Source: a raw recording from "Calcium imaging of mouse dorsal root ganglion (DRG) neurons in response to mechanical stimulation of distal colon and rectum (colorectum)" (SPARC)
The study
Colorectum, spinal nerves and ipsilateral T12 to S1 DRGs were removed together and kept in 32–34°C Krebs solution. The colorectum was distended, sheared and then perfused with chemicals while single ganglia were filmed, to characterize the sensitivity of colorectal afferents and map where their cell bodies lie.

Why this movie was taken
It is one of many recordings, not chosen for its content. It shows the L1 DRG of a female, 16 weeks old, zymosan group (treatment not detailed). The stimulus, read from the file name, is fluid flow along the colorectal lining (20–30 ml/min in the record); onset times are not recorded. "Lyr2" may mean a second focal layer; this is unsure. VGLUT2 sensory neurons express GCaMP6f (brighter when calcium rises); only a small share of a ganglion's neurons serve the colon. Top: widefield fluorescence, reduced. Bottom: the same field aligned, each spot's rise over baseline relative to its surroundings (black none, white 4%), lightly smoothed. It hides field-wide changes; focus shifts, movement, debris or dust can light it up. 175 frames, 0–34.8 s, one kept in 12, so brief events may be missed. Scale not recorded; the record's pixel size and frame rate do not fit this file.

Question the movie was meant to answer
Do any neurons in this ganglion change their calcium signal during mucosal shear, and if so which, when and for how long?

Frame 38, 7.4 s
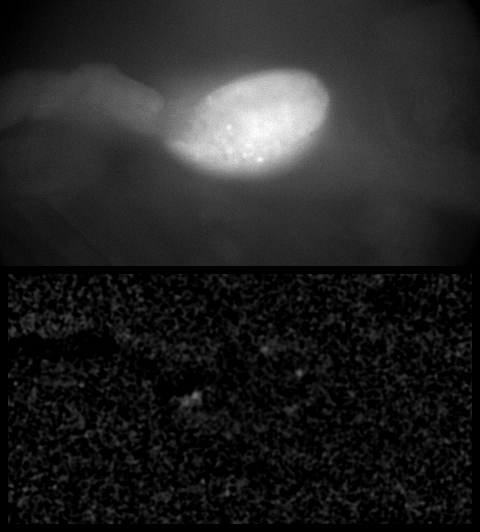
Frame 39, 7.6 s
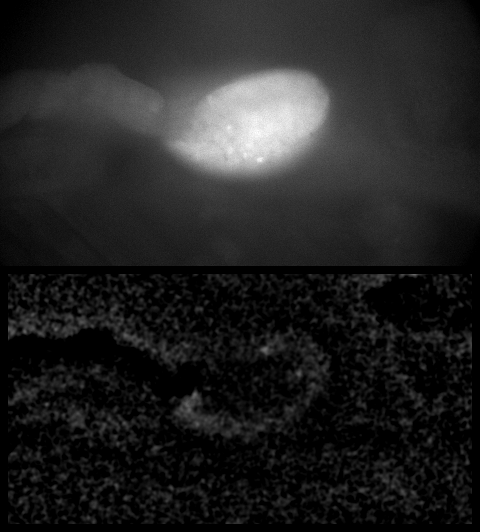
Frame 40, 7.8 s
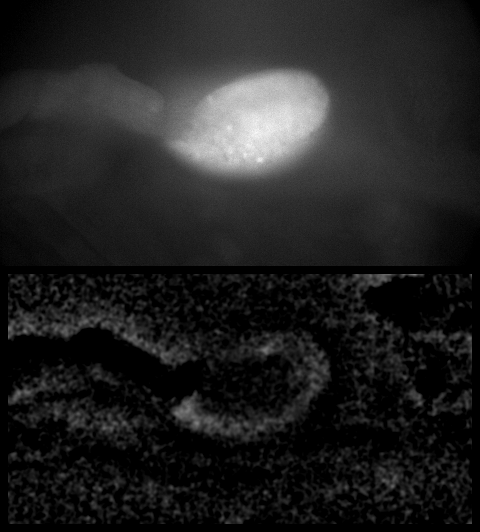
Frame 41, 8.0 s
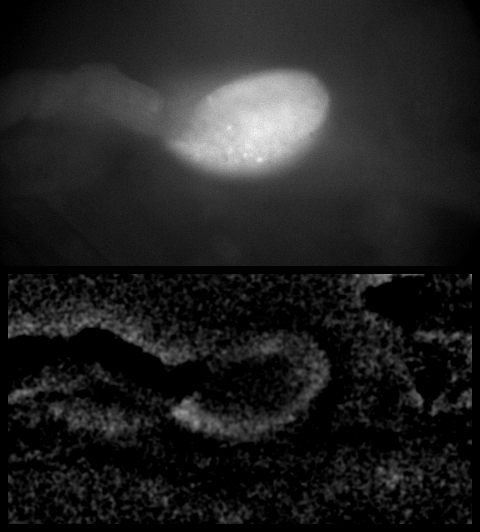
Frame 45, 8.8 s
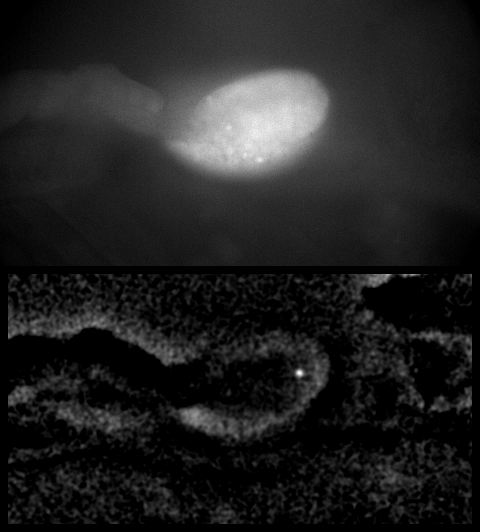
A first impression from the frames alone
One neuron gives three bouts of calcium activity, each smaller and shorter than the last. Seen: the cell rises to about 6% above baseline and holds it for about 5 s. It dips to 4%, recovers to 5% and clears by 18.4 s. It then gives a bout of about 3.4% (19.0-21.4 s) and one of about 2.2% (near 24.3 s), and is silent for the last 10 s or so. The signal stays fixed in the tissue through lighting changes and jolts. Established: a mucosal afferent is classically silent at rest and bursts briefly to stroking. Inference: a long plateau followed by shrinking bouts suits a slowly adapting afferent, a sensitized cell, or a burster running down. Photobleaching is unlikely to shrink the bouts this fast while the ganglion's own brightness barely changes.

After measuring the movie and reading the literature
A nerve cell already active before gut stimulation
One mouse sensory nerve cell brightened for about 17 seconds in fading, bumpy waves during flow through the colon, but in four of four other recordings of the same ganglion it was already bright when filming began, so the fading waves cannot be read as adaptation to flow and may be the cell's own on-and-off activity.

Untested first: there is no stimulus log, unstimulated recording, nerve block or tracing, so neither cause nor colonic origin is known.

One cell body near the rounded end of this L1 ganglion changes its calcium signal. After re-registering the fluorescence and dividing by a local ring, it is flat until about 6 s, rises in two steps (about 2% at 7 s, steeply from 8.4 s), stays near 6-7% until 14 s and falls until about 26 s. None of 181 control spots comes close. The spot is soma-sized and fixed in the tissue through the lighting drop and jolts, so it is very likely a neuron.

The description needs editing. The fall carries waves peaking at 16.2, 20.4 and 24.4 s, each smaller, but the signal is still 2.25% at 18.0-18.6 s and reaches baseline only near 23 s. The last wave overlaps a neighbouring spot that switches on at 22.8 s; unmixed, the cell gives 3.35% and the neighbour 2.39%.

The strongest test is the same cell in other films. In four of four other films of this ganglion it is raised from the first frames, above all 200 control spots, as a compact spot at the same place. It wanes at different times. In the other flow film it is active before the pulses and falls during them, while another neuron rises and holds.

Several results weaken this. The main film's rise comes about a second after the inferred flow start. The neuron that responds in the other flow film does not respond in this one, so failure to repeat is weak evidence. Slight movement begins at 4.2-4.8 s in three films, leaving only about 4 s surely before it. Activity left over from earlier stimulation cannot be excluded. One of twelve distension windows shows a rise and four show falls.

I therefore favour intermittent activity not driven by flow, at about 55%, for this one cell; a shear response keeps about 25%. Shrinking waves in a single trial do not show adaptation, sensitization or a burster.

The laboratory's papers describe shear-evoked transients and summation but, where read or searched, no ongoing activity. The nearest opened paper, PMC11017743, already documents spontaneous calcium activity in mouse DRG neurons, commoner in inflammation and mostly stopped by nerve block. What is left is one unproven example, and a caution: classifying a cell from one flow trial can count ongoing activity as a mechanical response.

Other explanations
1. Shear response, possibly slowly adapting (first reader), about 25%. For: onset within ~1 s of inferred flow start. Against: in the one other shear movie it is active before flow and falls; waning from ~14 s while pulses continue to ~27.6 s. The comparison is one trial against one trial.

2. Left-over or handling-evoked activity (previous stimulus, the ~6 s movement, or whatever dimmed the light at 7.6-11.4 s), about 12%. For: raised from the first frame in 4 of 4 movies; plateau overlaps the dimming and jolts in the main one. Against: in the main movie the cell starts silent, and its onset precedes the dimming and the 9.2 s jolt.

3. Ongoing activity turned down by flow, distension or excitation light, about 5%. For: wanes in 5 of 5. Against: no common time; in the main movie it starts silent under the same light and switches on.

4. Optical artefact, about 3%. Against: fixed soma-sized spot, same cell in 5 of 5 movies, flat controls.

5. Two coupled cells, low: the neighbour is at 0.15% during the cell's plateau.

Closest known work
Nearest, opened in part: PMC11017743, spontaneous GCaMP6s transients in mouse L4 DRG in vivo; 10.2% of neurons in controls, 31.5% one day after CFA, mostly stopped by lidocaine on the nerve. Same: stimulus-free calcium activity in DRG neurons. Different: ganglion, preparation, nerve block. Left as new: only one example in an ex vivo L1 ganglion, without the block that would prove its kind.

- PMC7991386 (opened): same laboratory, method and flow. Shear-evoked spikes usually below 2 Hz; 0.5 Hz transients last 1.3 s and higher rates summate. No waning waves or activity before the stimulus in the parts read.
- PMC6513768 (opened in part): same method in L5-S1; Fig 3C caption is a typical shear trace. Transients return in 1-2 s and summate above 0.5 Hz, so a 5 s plateau implies repeated firing (inference). Search for 'spontaneous' gave no hit.
- PMC6288476 (opened in part): colorectal mucosal afferents are generally silent at rest and burst briefly to stroking; this cell does not fit that.
- PMC12140901 (not opened, abstract opening only): adjacent DRG neurons firing together after nerve injury; not the pattern here.

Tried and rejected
- Tissue rhythm as the cause of the waves: correlation, pulse averages and phase-shuffled surrogates, not significant. The rhythm is plainly visible at the ganglion's left edge, so such an artefact can be seen.
- Lighting drop as the cause of the plateau: amplitude continues across its end.
- Third bout as purely the neighbour: rejected by joint fit, though the neighbour supplies much of the brightened area.
- Light-on or bleaching decay for the raised starts: 200 controls per movie do not show it; main movie starts at baseline; excess is a compact spot.
- Baseline choice: measured against the lowest 3 s anywhere, the start is still raised 4.7, 2.5, 3.8 and 3.2% in the other four and 0.1% in the main movie.
- Processing: registration, ring division and averaging cannot easily make a spot in one place with different timing per movie when the same steps leave controls flat. Keeping 1 frame in 12 can hide or alias fast transients, so wave shape and spacing are less certain than the slow rise and fall. A 35 s excerpt cannot show what came before.

